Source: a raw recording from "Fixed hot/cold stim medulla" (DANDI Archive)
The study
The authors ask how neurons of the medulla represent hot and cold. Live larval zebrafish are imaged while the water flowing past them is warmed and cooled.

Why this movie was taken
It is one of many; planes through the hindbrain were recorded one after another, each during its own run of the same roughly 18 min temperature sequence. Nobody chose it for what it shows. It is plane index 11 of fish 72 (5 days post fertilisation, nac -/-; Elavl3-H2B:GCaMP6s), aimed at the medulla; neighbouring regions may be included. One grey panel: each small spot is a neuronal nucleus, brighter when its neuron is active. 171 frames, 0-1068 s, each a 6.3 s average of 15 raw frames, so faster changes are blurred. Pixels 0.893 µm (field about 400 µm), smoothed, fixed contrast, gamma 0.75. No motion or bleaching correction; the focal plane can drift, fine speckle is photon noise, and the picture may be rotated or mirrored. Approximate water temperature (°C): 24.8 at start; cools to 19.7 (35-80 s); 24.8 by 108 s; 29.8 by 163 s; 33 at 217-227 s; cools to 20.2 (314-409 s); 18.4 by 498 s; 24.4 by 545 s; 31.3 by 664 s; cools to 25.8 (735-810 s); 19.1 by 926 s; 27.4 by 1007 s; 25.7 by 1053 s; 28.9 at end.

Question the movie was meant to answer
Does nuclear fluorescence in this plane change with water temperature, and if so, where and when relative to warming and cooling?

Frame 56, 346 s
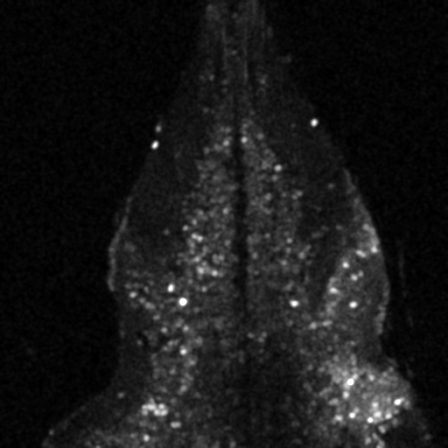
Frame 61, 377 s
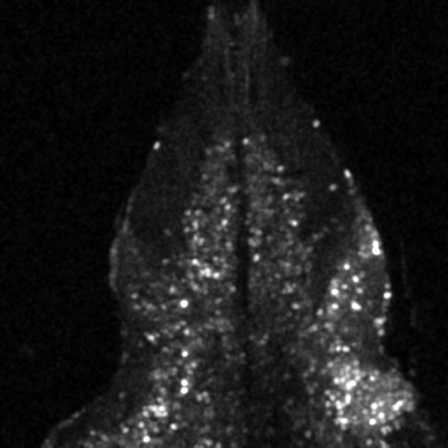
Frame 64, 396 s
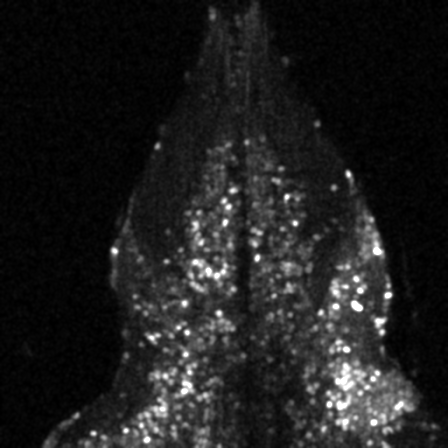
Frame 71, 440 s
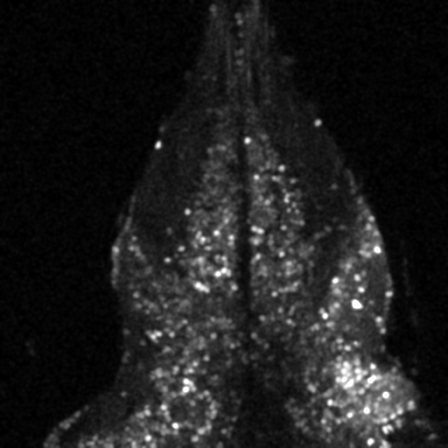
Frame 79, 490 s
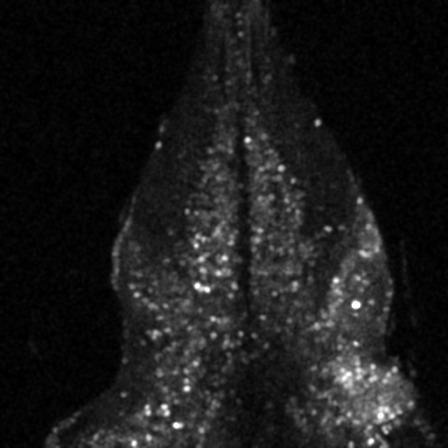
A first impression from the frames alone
One lateral nucleus stays on through cold plateaus but switches off at the start of rewarming. Frames: this nucleus strengthens while the water is still fairly warm (346 s, 785 s), becomes one of the brightest in the field, stays bright through the cold plateau (484-490 s, 955-974 s) while neighbours fade, and is faint at 88, 521 and 986 s. It switches on at a warmer temperature than the one at which it switches off, so it is not a simple thermometer. Inference: persistent cold-related input gated off by warming, perhaps an integrator or a state cell. It was also bright by 25 s, before the first cooling, which is unexplained. In warm phases a trio of nuclei occupies about the same spot, so its identity in those frames is uncertain.

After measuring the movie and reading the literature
Cold-responsive hindbrain cell dims as rewarming begins
In one zebrafish larva, a cold-responsive hindbrain nucleus dimmed soon after each of three rewarmings began, while the water was still colder than when it had lit up; this looks like sensitivity to the direction of temperature change, already known in cold-sensing cells, rather than a memory cell.

This single nucleus does what the reader saw, with limits. It dims in three of three rewarmings, at about 20-22.5 °C, although it lights up at 24.5-28.7 °C (half level) on cooling. A thermometer seen through a slow indicator would err in the opposite direction.

The serious threat is focus. Only one plane was recorded, it shifts with the stimulus, and an outline index correlates -0.80 with the cell. The decisive volumetric test cannot be run. The available test compares frames in which the cell's surroundings look alike (r>=0.7), taking the cooling frame at the same or warmer water. Of 8 pairs, 6 are clearly brighter on cooling, 1 is equal and 1 reversed; both exceptions come in the first 20 s of rewarming, before the cell has dimmed. Landmarks around it persist while it fades and change only afterwards, at 528 s, when the trio appears. I judge the dimming to be mostly activity.

Is it special? Without focus control, 97 of 128 scorable cold-related sites switch on warmer than they switch off in all three episodes, and a majority do so in the long cold episode in 5 of 5 other movies. With focus matching this shrinks: in this plane 71 of 120 sites are brighter on cooling, 22 by more than a tenth of their range, while 19 are clearly reversed. So I do not claim that the whole population has the property. The target is at the strong end: 8 of 128 sites have at least 3 °C asymmetry in all episodes.

The memory-cell idea fares badly but is not excluded. Holding near 25 °C without rewarming lets the signal decay from 179 to about 125 in some 40 s; 50 of 58 active cold sites in this plane also end lower, though only 17 of 40 and 8 of 18 in two other fish. The flat plateau is partly display clipping: the unclipped halo falls from 115 to 84. A cooling-rate term improves a level-only model from 0.54 to 0.77 of variance; a warming-rate term adds little, and focus terms alone reach 0.67, so this is support, not proof.

Best reading, inferred: a slowly adapting cold neuron driven by level and direction of change. Whether warming inhibits it, and by what circuit, was not tested. The step in brightness at 18-25 s, before cooling, is unexplained.

The record contains no results and no source paper was found. The nearest opened paper, PMC8374708, shows mouse spinal cold cells that adapt in held cold and return to baseline within their responsive range. Cool coding relative to change is also known in mouse cortex, and warming inhibits insect cold receptors. What is left is one zebrafish example.

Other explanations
1. Nucleus mainly leaves focus at rewarming: about 15%. For: outline index r -0.80; outline terms explain 0.67-0.71 of variance; the population effect shrinks with focus matching. Against: local landmarks preserved (r 0.82-0.87) at 94-100, 509-521 and 986-993 s while the core drops to 79-107; the visible plane change follows at 528 s. In-plane landmarks cannot exclude a small axial tilt.
2. Latch, integrator or state cell: about 7%. For: signal kept through 409-498 and 926-971 s. Against: in the 25.8 to 24.8 °C hold, with no rewarming, the core decays 179 to 123-126 in about 40 s with surroundings matched at r 0.79-0.89. This was one hold in one cell; 50 of 58 active cold sites in this plane also end lower, but in the two other fish only 17 of 40 and 8 of 18 do.
3. Static thermometer with slow indicator or thermal delay of the fish: about 4%. Delay predicts the opposite sign. A probe lagging the fish could mimic part of it; probe timing not testable.
4. Two nuclei at one position: about 4%. For: trio and merging neighbour. Against: continuous position and graded dimming.

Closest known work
PMC8374708 (opened in passages), nearest: mouse spinal lamina I projection neurons. Same: cold-responsive second-order cells adapt in held cold and return almost to baseline when temperature returns, even to a baseline inside their responsive range. Differs: mouse spinal cord, seconds-long ramps, faster adaptation, described as coding end temperature. It also describes Ran et al. (not opened) as finding dorsal-horn cold responses sensitive to change rather than absolute temperature.
PMC9946826 (opened in passages): mouse cortex; transient and sustained cool cells, cooling coded relative to change. Differs: cortex, short stimuli.
PMC4843090 (opened in passages): insect cold receptors excited by cooling, inhibited by warming. Differs: insects, peripheral.
PMC10624821 (abstract only): fly second-order thermosensory ON responses to either direction.
Left as new: only the instance, in larval zebrafish medulla with minute-long holds.

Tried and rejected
Whole-frame similarity mixes in activity, so not usable alone as a focus measure. A focus index from non-temperature sites disagreed with the outline index (r with target 0.52 and -0.80), so neither was trusted alone. Planes 3, 5 and 17 correlate only about 0.06-0.17 with this plane, useless for depth. Outline-only frame matches nearly tied at r about 0.9. Checks failed or stopped part-way and were rerun (16, 19, 38). My first claim that most cold sites share the asymmetry was narrowed after focus matching. Could the processing have produced it? Averaging 15 raw frames (6.3 s) blurs onset times but is the same for cooling and warming, so it cannot create the asymmetry; fixed contrast clips the core and flattens the plateau; smoothing lets neighbours merge; a single optical plane without motion correction is the one real route to a false asymmetry.

